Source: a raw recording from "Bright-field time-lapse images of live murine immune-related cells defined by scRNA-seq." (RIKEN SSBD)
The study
The depositors filmed single live mouse cells in bright field, then isolated each with an automated cell picker and assigned its type by single-cell RNA sequencing. One set covers three cell lines (T cell, leukemia, hematopoietic progenitor); the other covers primary peripheral blood mononuclear cells (CD4+ T, CD8+ T and B cells).

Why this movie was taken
It is one of many recordings pairing a live cell's appearance with its sequencing-defined type; it was not chosen for any event. It shows one primary CD4+ T cell. Greyscale transmitted light, Nikon Ti2-E inverted microscope, 20x objective, one focal plane; there is no reporter, and brightness is optical contrast that depends on focus. 30 frames, 1 min apart, 0 to 29 min. The field is 32 x 32 µm, enlarged 4x (bicubic) to 0.08 µm per pixel from 0.32 µm, so fine detail is limited. Contrast is fixed; no frames were dropped or averaged. The crop appears re-centred on the cell in each frame (inferred), so travel across the dish cannot be read. No treatment, stimulus or control is recorded; medium, temperature and substrate are unknown.

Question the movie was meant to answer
What do the shape, outline and internal contrast of a CD4+ T cell look like over about half an hour, and do they change?

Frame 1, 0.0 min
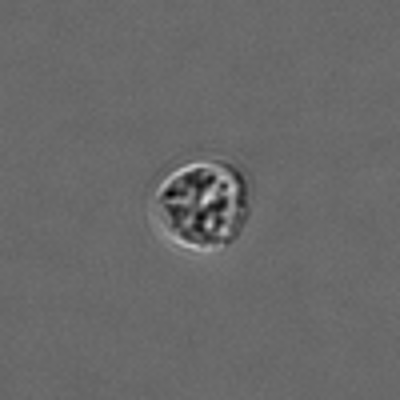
This is a single primary mouse CD4+ T cell, a helper lymphocyte that in the body circulates through blood and lymphoid organs, using its T-cell receptor to scan for peptide on MHC class II. In its resting state such a cell is mostly nucleus, with condensed chromatin wrapped by a thin shell of cytoplasm holding a few mitochondria and the centrosome. Beneath the membrane, an actomyosin cortex keeps it round. When Rac-driven actin assembly and myosin contraction become asymmetric, T cells polarise into a leading edge and a rear uropod, often within minutes. With no recorded stimulus, the movie asks how much of this shape and internal change occurs spontaneously over half an hour.

At the start the cell is intact and compact, about 7 to 8 µm across, which fits a small, unblasted lymphocyte. It is nearly round but not symmetric: one side narrows to a blunt corner, while the opposite side carries a crescent outside the coarsely mottled interior. That crescent is probably cytoplasm beside an off-centre nucleus, perhaps a shallow protrusion, though a tilted cell in one focal plane could look similar. The mottling probably combines chromatin clumps and overlying organelles, which cannot be separated without a label. A single frame cannot show whether the cell is polarising.

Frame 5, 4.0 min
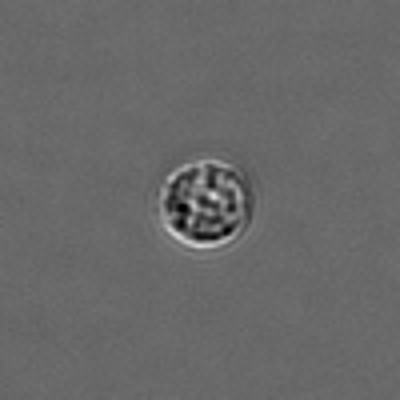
The T cell is changing shape without committing to a polarity axis. Its blunt corner is gone within a minute, the outline becomes slightly oval at 2 min and angular again at 3 min, and by 4 min the cell is nearly round. Its width stays about the same, so these are brief deformations without obvious swelling or spreading. Small, short-lived imbalances between cortical tension and actin-driven protrusion could produce them, probably without the sustained asymmetry needed to form a leading edge and uropod.

The internal mottling is rearranged almost every minute, so individual clumps cannot be followed. Rocking or rolling of a loosely attached cell is a strong alternative, because it would change both the outline and the organelles in focus; nuclear rotation or organelle movement could also contribute.

The crescent varies in width but stays on the same side while the interior changes, so my earlier reading of it as cytoplasm is less secure: it may be partly optical edge shading.

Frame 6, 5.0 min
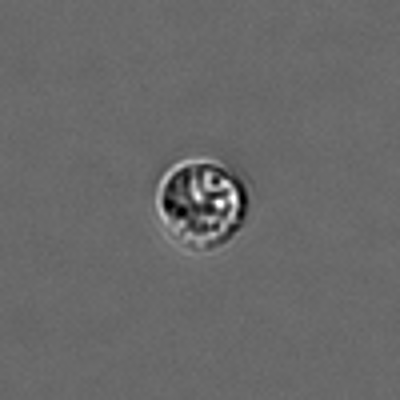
The T cell keeps its rounded shape while its optical asymmetry sharpens, so this is more likely a change in tilt or height than a protrusion. The crescent is thicker and stronger and wraps farther around its flank, but the outline is the roundest so far, its long and short axes differing by only a few per cent. A true bulge of cytoplasm should have made it less round. The crescent meets the rest of the rim at what looks like a small shoulder, but this is mainly where the border reverses contrast; any step in the outline is no more than about 0.4 µm, close to the resolution limit. The crescent therefore does not settle whether cytoplasm lies beside an off-centre nucleus. A low swelling of locally weakened cortex remains possible, if it points mainly up or down.

The cell is still compact, with little change in overall size. Contrast across the whole interior has risen along with the crescent, and the rim has faded along another part of the edge, as expected if a rounded cell has rolled or shifted in height and brought an existing asymmetry into view. A pair of dense spots opposite the crescent may be the pair seen a minute ago, slightly rotated, but their identity is uncertain.

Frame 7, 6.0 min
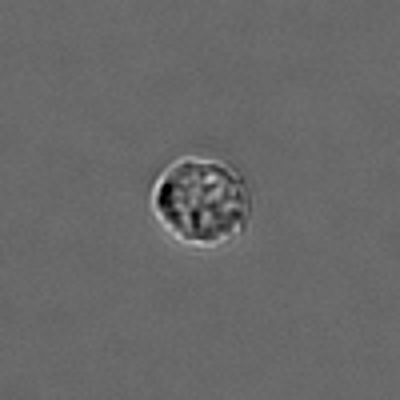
The T cell has lost its thick crescent within a minute, with almost no change in size, so the crescent was not a stable feature of its anatomy. That flank now has only a faint, broken border. A roll or a change in height is the simplest explanation, because the outline was round when the crescent was strongest; flattening into a thin margin that gives little contrast is also possible. Such a rapid loss weakens my reading of the crescent as a fixed pocket of cytoplasm beside the nucleus.

The cortex does deform slightly elsewhere: the outline has a shallow dent on one side, and the flank opposite the former crescent narrows to a blunt corner. Length and width change by less than the movie can resolve, so this is a local change in curvature without measurable elongation or swelling. A dense patch lies against the membrane at the corner, perhaps the earlier pair of spots brought together. Uneven contraction fits the dent and corner, but the weaker internal contrast suggests the focal plane through the cell changed too.

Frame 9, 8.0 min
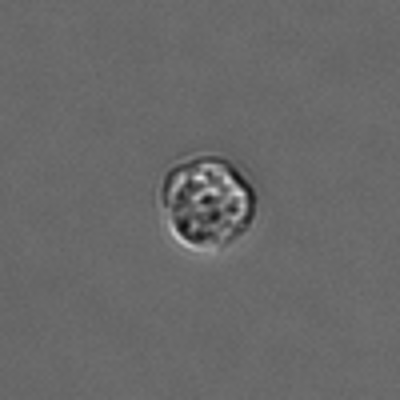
The T cell makes a brief, local deformation and draws it back in within about a minute. At 7 min it pushes a blunt lobe from the flank that carried the early crescent, with a shallow notch where the lobe joins the body. By 8 min the notch has gone and the cell is compact again, leaving only an angular bend on that flank. Locally weak cortex yielding to internal pressure, or a burst of actin assembly, could produce the lobe, with actomyosin tension then pulling it back. One-minute sampling cannot separate these, and rolling could add to the change; in other T cells a single bleb can expand and retract in under a minute (PMC7028084).

This is the first clear outward deformation of the crescent flank, since the outline there was round at 5 min. The remaining bend suggests that the flank has not fully relaxed, though rolling makes it uncertain that it is the same patch of membrane. The strong border now wraps farther around the cell, and part of the edge has reversed contrast, so a change in height or tilt is likely: border thickness alone does not measure cytoplasm. The interior is rearranged again, and no stable front or uropod has formed.

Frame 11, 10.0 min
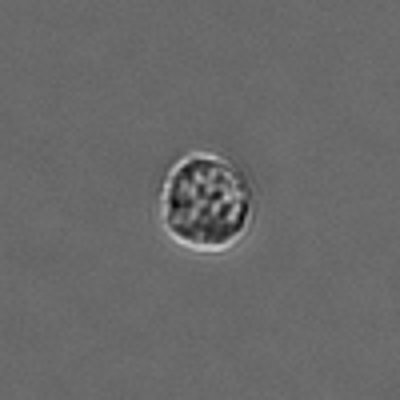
The T cell goes on deforming slightly without holding an axis: it is oval at 9 min and still oval at 10 min, but its long axis has swung by about 60 to 70°. At 9 min it is longer across the former crescent axis and narrower at right angles to it. The flank opposite the crescent becomes ragged, with a small lobe at its shoulder and faint material just beyond the edge. These could be a small bleb and a thin ruffle or microvilli, made where the cortex loosens or actin assembles locally. By 10 min the lobe and faint material are gone and the outline is smooth, about 8 by 7 µm. Cortical tension could have pulled the ragged flank in while another part of the cortex yielded, but a roll would also re-orient an oval cell. The ragged flank lies opposite the one that put out a lobe at 7 min, so deformation is not confined to one side, unless rolling carried the same membrane patch around.

The edge contrast has now reversed around most of the cell, so it has probably shifted in height relative to the focal plane, which may hide a thin margin. A compact spot inside the rim at 9 min also disappears; it could be a vesicle or local lensing. There is still no lasting front or uropod.

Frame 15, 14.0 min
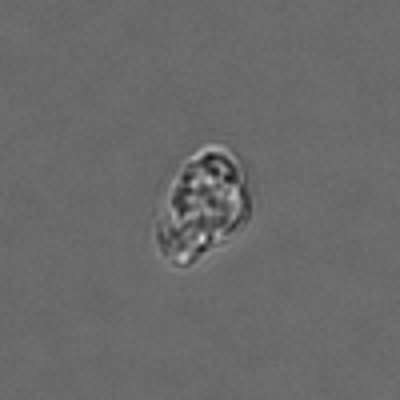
The T cell has broken out of its rounded state and taken on a polarised-looking shape, with most of the change occurring in the last minute. From 10 to 13 min it stays compact, though one flank becomes uneven. At 13 min a dark arc divides the interior into two zones, perhaps as the nucleus and organelles shift aside or the cell tilts. By 14 min the cell is about 10 µm long and 6 µm wide, with a broad lobe joined to the main body at a constriction.

The larger mottled body probably holds the nucleus, while cytoplasm and organelles fill the lobe, where compact bright spots could be vesicles. Cortical contraction around the body, or local actin assembly, could drive this. The hand-mirror outline resembles motile T cells, but without travel to read, the lobe could be a leading protrusion, a uropod or a large bleb. Tilting could have revealed an existing extension. Whether it persists will separate polarisation from another brief deformation.

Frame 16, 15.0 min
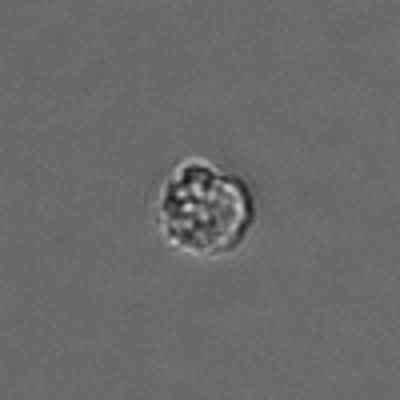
The T cell has lost its large lobe within a minute and is compact again, about 7 to 8 µm across, so the hand-mirror shape at 14 min was another brief deformation, not lasting polarisation. Cortical actomyosin probably drew the lobe back in, as when a bleb regains its contractile cortex or a protrusion loses its actin support. The pale-edged cap and neighbouring dark-edged flank keep roughly their places, which favours retraction over a large roll, although tilting could still hide part of the lobe above or below the body.

At the end opposite the lost lobe, the cap now stands out as a small knob, set off by a notch at its shoulder. Pressure from the contracting side could have pushed it out, but a narrower cap was already there at 14 min, so it may only have become sharper. Compact bright spots crowd the half nearer the former lobe; they could be organelles carried back with its cytoplasm, or local lensing.

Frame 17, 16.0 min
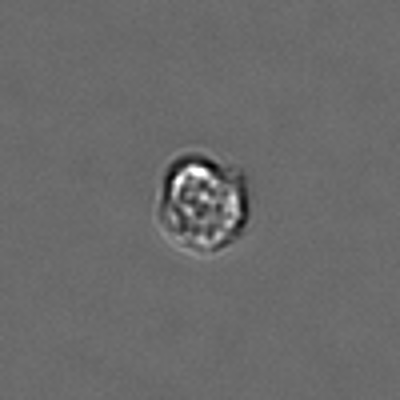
The T cell stays compact, about 8 by 7 µm, and the large lobe does not return. The small knob has broadened into a rounded dome that merges smoothly with the body on one side, probably as its cortex relaxes and cytoplasm redistributes into it. The notch at its other shoulder remains, so some of the surface shape outlasts a minute. A local band of contracted cortex could hold this fold, as could a dent between two bulging regions.

Beside the notch, the neighbouring flank now ends in a small, faint spur, possibly a thin ruffle, a short protrusion or a membrane fold seen edge-on.

The dome's border has reversed contrast while the adjacent flank keeps its dark edge, so this end has probably changed height or thickness, and some of the broadening may be optical. The bright spots no longer crowd one half, which fits organelles redistributing or a tilt, and weakens the idea that they marked cytoplasm carried back from the lobe.

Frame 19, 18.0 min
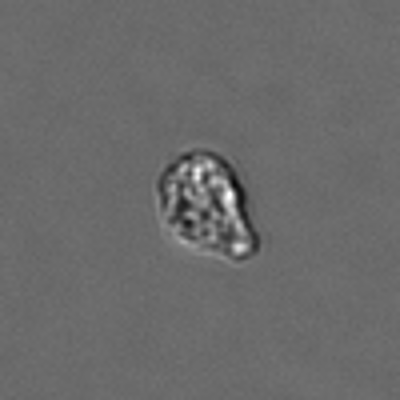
The T cell has polarised in shape for a second time, again mostly within a minute. At 17 min it is still compact, with the dome and notch gone, so that fold lasted only about a minute or two. By 18 min the cell is a pear about 10 µm long, tapering into a blunt, knob-like projection some 2 µm across.

The broad body probably holds the nucleus, while contraction of the flanks could squeeze cytoplasm into the narrow end. One flank runs nearly straight into the knob and the other curves inward at its base. This taper resembles a uropod more than the broad lobe at 14 min did, but a small protrusion or bleb is possible, and without travel front and rear cannot be assigned. The bright spot in the tip could be an organelle or lensing by the rounded end.

The knob lies roughly opposite the former dome, as the 14 min lobe lay opposite the cap, hinting at a recurring weak axis. But the two projections point about 70° apart, so one patch of cortex made both only if the cell turned in between. The faint, broken border at 17 min suggests a focus or tilt change, which fits such a turn, or could mean that rolling exposed the knob.

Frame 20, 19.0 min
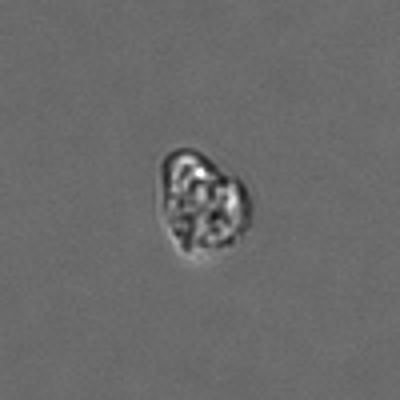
The T cell has lost its narrow projection within a minute, so the 18 min pear shape was not a stable uropod either. The cell shortens to about 8 to 9 µm by 7 µm, and the flank that ran straight into the knob now carries a sharp notch with a rounded bulge beyond it. Cortical tension probably drew the knob in while its cytoplasm spread into this bulge, with a local band of contracted cortex perhaps making the notch. The formerly broad end has narrowed into a smooth dome, so contraction seems to be shifting around the cell, not holding one end as the rear.

A bright spot inside the dome could be an organelle, but nothing links it to the one in the knob. At the end near the lost knob, a faint pale margin extends past the mottled interior; it may be a thin protrusion or an out-of-focus edge. With the interior rearranged too, rolling could account for part of the change.

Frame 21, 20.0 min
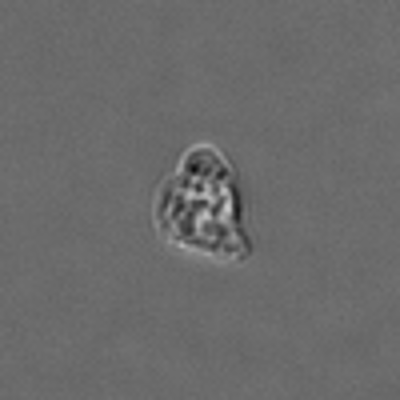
The T cell is now deforming in several places at once, so it looks multipolar rather than led by one front. The rounded bulge beyond the 19 min notch is gone, and that flank runs nearly straight down to a blunt foot, just under 2 µm across, at the end away from the dome. Cortical contraction probably flattened the bulge and pushed cytoplasm into the foot, though a new actin-driven protrusion would look the same. The foot points in the same direction as the 18 min knob, within about 10°, after a minute in which nothing projected there. This pole may therefore be prone to repeated protrusion, or the cell may have rocked so that one projection went out of view and returned.

The cell lengthens to nearly 10 µm but is no wider, so it is reshaping without clear swelling. The dome remains at the same end, but its border has reversed from dark to pale, so it has probably changed height or thickness. A step now marks its other shoulder, and below this a faint margin lies outside the mottled interior, perhaps a thin sheet of cytoplasm or an out-of-focus side of the body. Rolling could have exposed the foot and this margin together.

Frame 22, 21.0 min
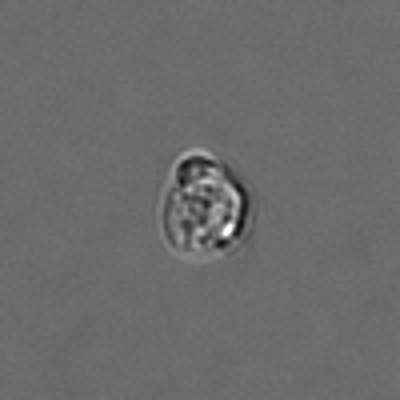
The T cell has retracted its foot within a minute but kept its dome, so the multipolar shape at 20 min has simplified to a rounded body with a single cap. The cell shortens to about 8 to 9 µm and stays roughly 7 µm wide, with a smooth curve where the foot projected. Cortical tension probably pulled the foot's cytoplasm back into the body, although a roll could have hidden it.

The dome has stayed at the same end since 19 min, much as the earlier cap did from 14 to 16 min, so some asymmetry outlasts the one-minute protrusions. It is now narrower, about 3 to 4 µm across, and a curved boundary separates it from the mottled body. This could be cytoplasm capping the nucleus or a bulge beyond a contracted cortical band, but overlapping parts of a tilted cell could look similar.

The intense spot near the former foot is probably lensing at a steep edge or a refractile organelle. The shoulder step and faint margin have merged into a smooth flank, so no spreading sheet is established.

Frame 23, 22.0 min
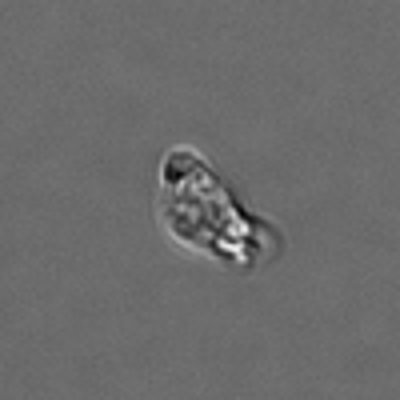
The T cell has stretched into its longest shape so far, about 11 to 12 µm by 6 µm, and for the first time extends a distinct clear lobe. It narrows as it lengthens, which fits flank contraction squeezing cytoplasm toward both ends rather than swelling. The dome persists at one end. At the other, near the former foot, a smooth, faint-edged lobe projects about 2 µm beyond the mottled interior.

The lobe lacks visible organelles, as expected of either a bleb filled with cytosol or a thin, actin-rich front. Its rounded outline slightly favours a bleb. Bright spots crowd its base, probably organelles held back behind it, though lensing at steep edges remains possible.

In motile T cells, mitochondria and the centrosome usually gather behind the nucleus, so granules beside the lobe do not simply mark it as the front. An upright cell tipping over could also look longer, but the dome's continuity favours some real reshaping.

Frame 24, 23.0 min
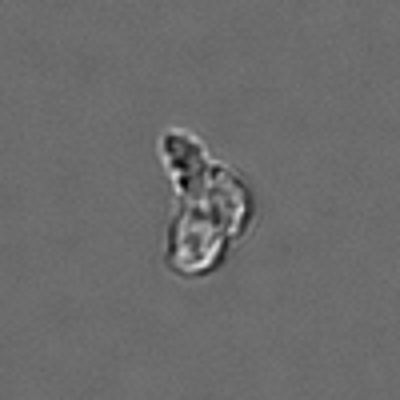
The T cell is now indented in several places at once, which divides it into three connected lobes. The dome at the persistent end has grown into a blunt projection about 3 to 4 µm wide. The rest has split into an end lobe and a side lobe with a sharp notch between them, and a broad concavity indents the opposite flank. The cell is about 12 µm long, and its projected outline is the largest so far, roughly a fifth greater than when it was compact at 21 min. A fixed volume can cover that area if the cell flattens or lies lengthwise, so swelling is not required, though it cannot be excluded without depth. Local cortical bands could be pinching in these folds while pressure or actin assembly pushes out the lobes.

The clear lobe has gone as a distinct feature: it was either retracted or filled with granular cytoplasm, and a faint margin beside the side lobe may be its remnant. No round nuclear body stands out, so the nucleus may be deformed between the lobes or masked by overlap.

Rolling could have exposed some folds. Dying cells can also become lobed, but no fragments have detached and earlier lobes were drawn back in, so active reshaping seems likelier.

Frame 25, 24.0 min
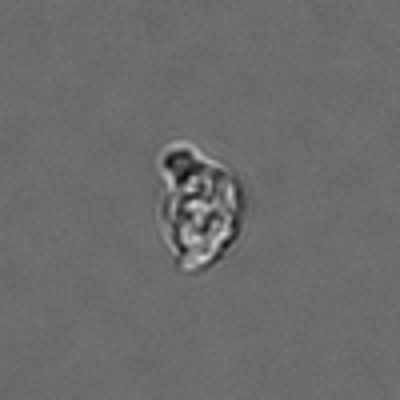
The T cell has undone its three-lobed shape within a minute, merging the end and side lobes into one mottled body while keeping a shortened projection at the persistent end. The sharp notch and the opposite concavity are gone, and the cell shortens from about 12 to 10 µm at a width of roughly 6 to 7 µm. Relaxation of local cortical bands could let the lobes rejoin as tension draws the long axis in. Recovery without detached fragments further supports active reshaping over death.

The projection is now a rounded knob nearly 3 µm wide. Some cap or projection has marked this end since 19 min, making it the longest-lasting asymmetry so far. That makes a uropod more plausible, though a recurrent bleb or broad protrusion fits too, and without travel it cannot be called the rear.

The opposite end tapers to a blunt point. Along the formerly concave flank, a faint margin lies outside the mottled interior: perhaps thin, organelle-poor cytoplasm filling the fold, or an out-of-focus edge exposed by rolling.

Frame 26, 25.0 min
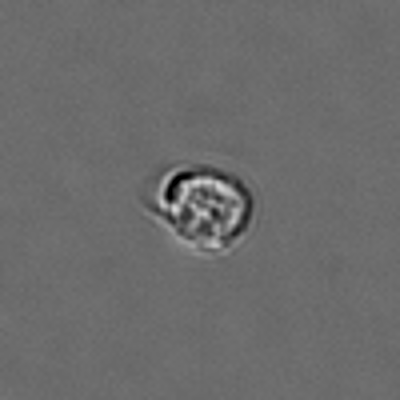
The T cell has rounded up and drawn in the knob that had marked one end since 19 min, making a stable uropod less likely than I suggested at 24 min. The cell shortens from about 10 µm to a body of 7 to 8 µm, and its tapered opposite end rounds off too. Cortical tension probably pulled both ends in together, although tipping onto one end could shorten the outline similarly. A strong, thick border remains near the former knob and may mark residual cytoplasm or a steep edge.

One flank is now nearly straight and continues into a thin, faint spur about 2 µm beyond the body. The spur could be a retraction fibre held by a small adhesion, a filopodium, or a thin membrane sheet seen edge-on. Its straightness fits tension, but attachment cannot be shown.

The mottled interior again looks round and centred, as in a compact lymphocyte, so the nucleus and organelles may have settled back, though the focal plane through the cell has probably changed too.

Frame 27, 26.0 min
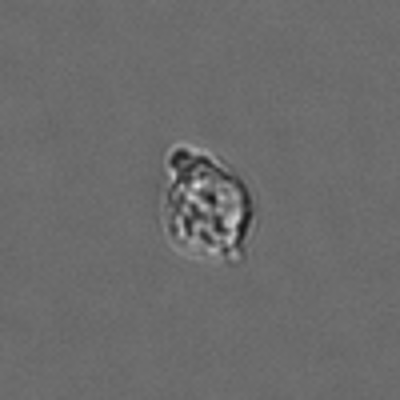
The T cell has lengthened again and put out a knob near the site of the one it drew in by 25 min, so this end seems prone to repeated protrusion. The body stretches from 7 to 8 µm to about 10 µm, and the new knob, about 2 µm across, sits on a slight neck. A weak patch of cortex that blebs repeatedly, or a lingering bias in actomyosin activity, could explain the recurrence. The 25 min rounding may also have been partly a tilt that hid the knob, so it counted less strongly against a uropod than I suggested.

At the opposite end, a smaller nub of about 1 µm has appeared, possibly a tiny bleb or retraction remnant. The thin spur is gone, either retracted, released or rotated out of view. Along one flank, a faint margin lies outside the mottled interior, perhaps thin cytoplasm or an out-of-focus edge. The thick border beside the former knob has also vanished, so tilt or height probably changed along with shape.

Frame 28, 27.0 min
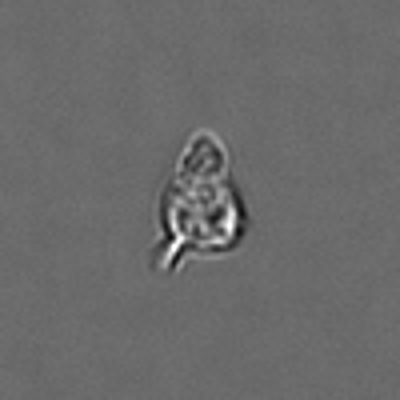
The T cell has taken on its clearest two-ended shape so far, with a broad dome at one end and a thin, straight stalk at the other. The 2 µm knob has been replaced by a granular dome about 4 µm across, as if more cytoplasm had been squeezed into that end. The stalk extends about 2.5 µm from a rounded body nearly 7 µm wide, and may have grown from the small nub seen at 26 min. Both ends sit farther around the cell in the same direction, so it has probably turned as well as reshaped.

The straight stalk fits a tethered retraction tail under tension or a narrow uropod, though a thin protrusion is possible; its faint tip may lie out of focus. If it is a tail, the dome would be the front, contrary to my 24 min suggestion that the persistent end could be a uropod. A small ring at the waist could be a vesicle or lensing.

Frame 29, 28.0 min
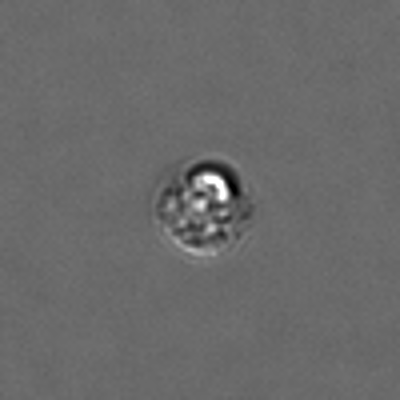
The T cell has collapsed its two-ended shape within a minute, shortening from about 11 µm to a compact body of roughly 8 µm, so the stalk and dome did not mark a lasting front and rear. Cortical tension probably drew the dome into the body while the stalk was retracted or released. No trace of the stalk remains at the edge, which weakens my 27 min idea of a firmly tethered tail, although it could now lie above or below the focal plane.

On the side of the former dome, a strongly refracting cap about 4 µm across, close to the dome's width, ends at a small shoulder. It could be the dome's remnant, drawn in and thickened. A cell tipped onto one end could look the same, with the dome foreshortened and the stalk hidden, so part of the rounding may be tilt. The scattered mottling shows no clear nuclear boundary. A faint margin along one flank could be thin cytoplasm or an out-of-focus edge.

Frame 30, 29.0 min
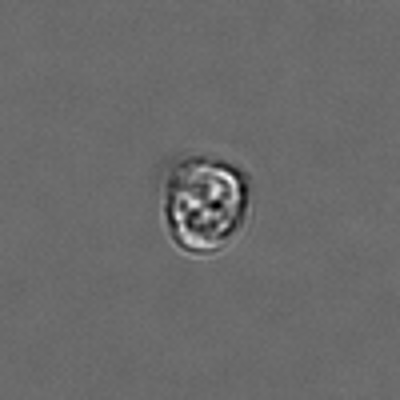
The T cell has settled into a smooth, compact oval, about 8 by 6.5 µm, so the movie ends close to the size and shape in which it began, though slightly more oval. The thick cap and its shoulder have gone, leaving a nearly continuous border that fades only at one blunt corner. Cortical tension probably finished drawing the dome's cytoplasm into the body, although tilt could contribute. The border contrast is now more even around the cell, but it is reversed compared with most of the rim at the start, so the cell probably sits at a different height and its internal contrast cannot be compared directly with the first frame. The faint flank margin has also gone, so no spread sheet of cytoplasm is supported.

A pale band inside much of the border may be cytoplasm around a mottled nucleus, but edge lensing could produce it too.

This cell stayed compact, with small deformations, until 13 min; from 14 min it switched repeatedly between compact and elongated or lobed forms, mostly within a minute, without a lasting front or uropod. Return to an intact, compact body argues against progressive death and fits a reversible, labile cortex; whether this is spontaneous or provoked by handling cannot be told.

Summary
A resting CD4+ T cell is mostly nucleus in a thin cytoplasmic shell, held round by a contractile actomyosin cortex. Local weakening, contraction or actin assembly can push out lobes, and cortical tension can draw them back. This cell began compact, 7 to 8 µm across, and until 13 min made only small deformations, including a blunt lobe at 7 min and slightly oval shapes at 9 and 10 min with differently oriented long axes. Larger changes followed: a broad lobe at 14 min, a pear shape at 18 min, stretching to 11 to 12 µm at 22 min, three lobes at 23 min (about 12 µm), and a dome with a stalk at 27 min. Most features vanished within a minute, but one end carried a dome or knob from 19 to 24 min and again at 26 to 27 min, while another pole projected at 18, 20 and 22 min and not at 19 or 21 min. The cell ended as an intact oval of about 8 by 6.5 µm. The mechanism is inferred, and rolling or tilt probably contributed to some changes.

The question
The movie answers the question partly. Shape and outline clearly change: the cell is nearly round at 1, 5 and 8 min, notched at 19 min, elongated with a knob at 24 min, and compact again at 29 min. The 14, 18, 22, 23 and 27 min frames show the other strong departures. Internal contrast changes too: the mottled pattern is rearranged almost every minute, while its grain size hardly changes and is close to the resolution limit. The rim reverses contrast several times, so focus, height and rotation cannot be separated from organelle movement. The movie cannot show migration, a true front or rear, or the cause. One cell cannot define typical behaviour: in other recordings of this dataset, one CD4+ T cell also alternated between compact and lobed forms, while another stayed rounded.

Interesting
1. Large deformations begin at 14 min. The cortex may have become more contractile, adhesion may have changed, or a soluble cue may have acted; in other work, serum makes a fraction of human naive CD4+ T cells polarise only transiently (PMC10562802). Another CD4+ T cell in the dataset showed the opposite order, lobed early and mostly compact from 19 min, so a common delayed response to recording or light is not supported. Confidence is high for the pattern in this cell, low for the cause. Longer recordings with varied light dose, temperature, serum and substrate would test this.

2. One end kept a dome or knob from 19 to 24 min, while the other pole protruded on and off. In Arp3-depleted cytotoxic T cells, blebs expand in about 19 s and retract in about 32 s (PMC7028084), so the brief lobes could be single blebs that one-minute sampling misses in between. The persistent dome lasted too long for one such bleb; it may be a weak cortical patch that blebs repeatedly, or lingering polarity that never stabilised. Confidence is moderate to low, because rolling could move other membrane there. Imaging F-actin, myosin and a uropod marker in 3D every few seconds, with myosin or Arp2/3 inhibition, would separate blebs, actin-driven fronts and uropods.

3. Internal texture reorganised almost every minute, even while the cell stayed compact, and a simple in-plane rotation does not explain it. The nucleus may turn, organelles may move, or the whole cell may roll out of plane. Confidence is high for the optical change, low for its cause. Nuclear, mitochondrial and membrane labels in fast 3D imaging, with the cell gently held in place, would distinguish these.

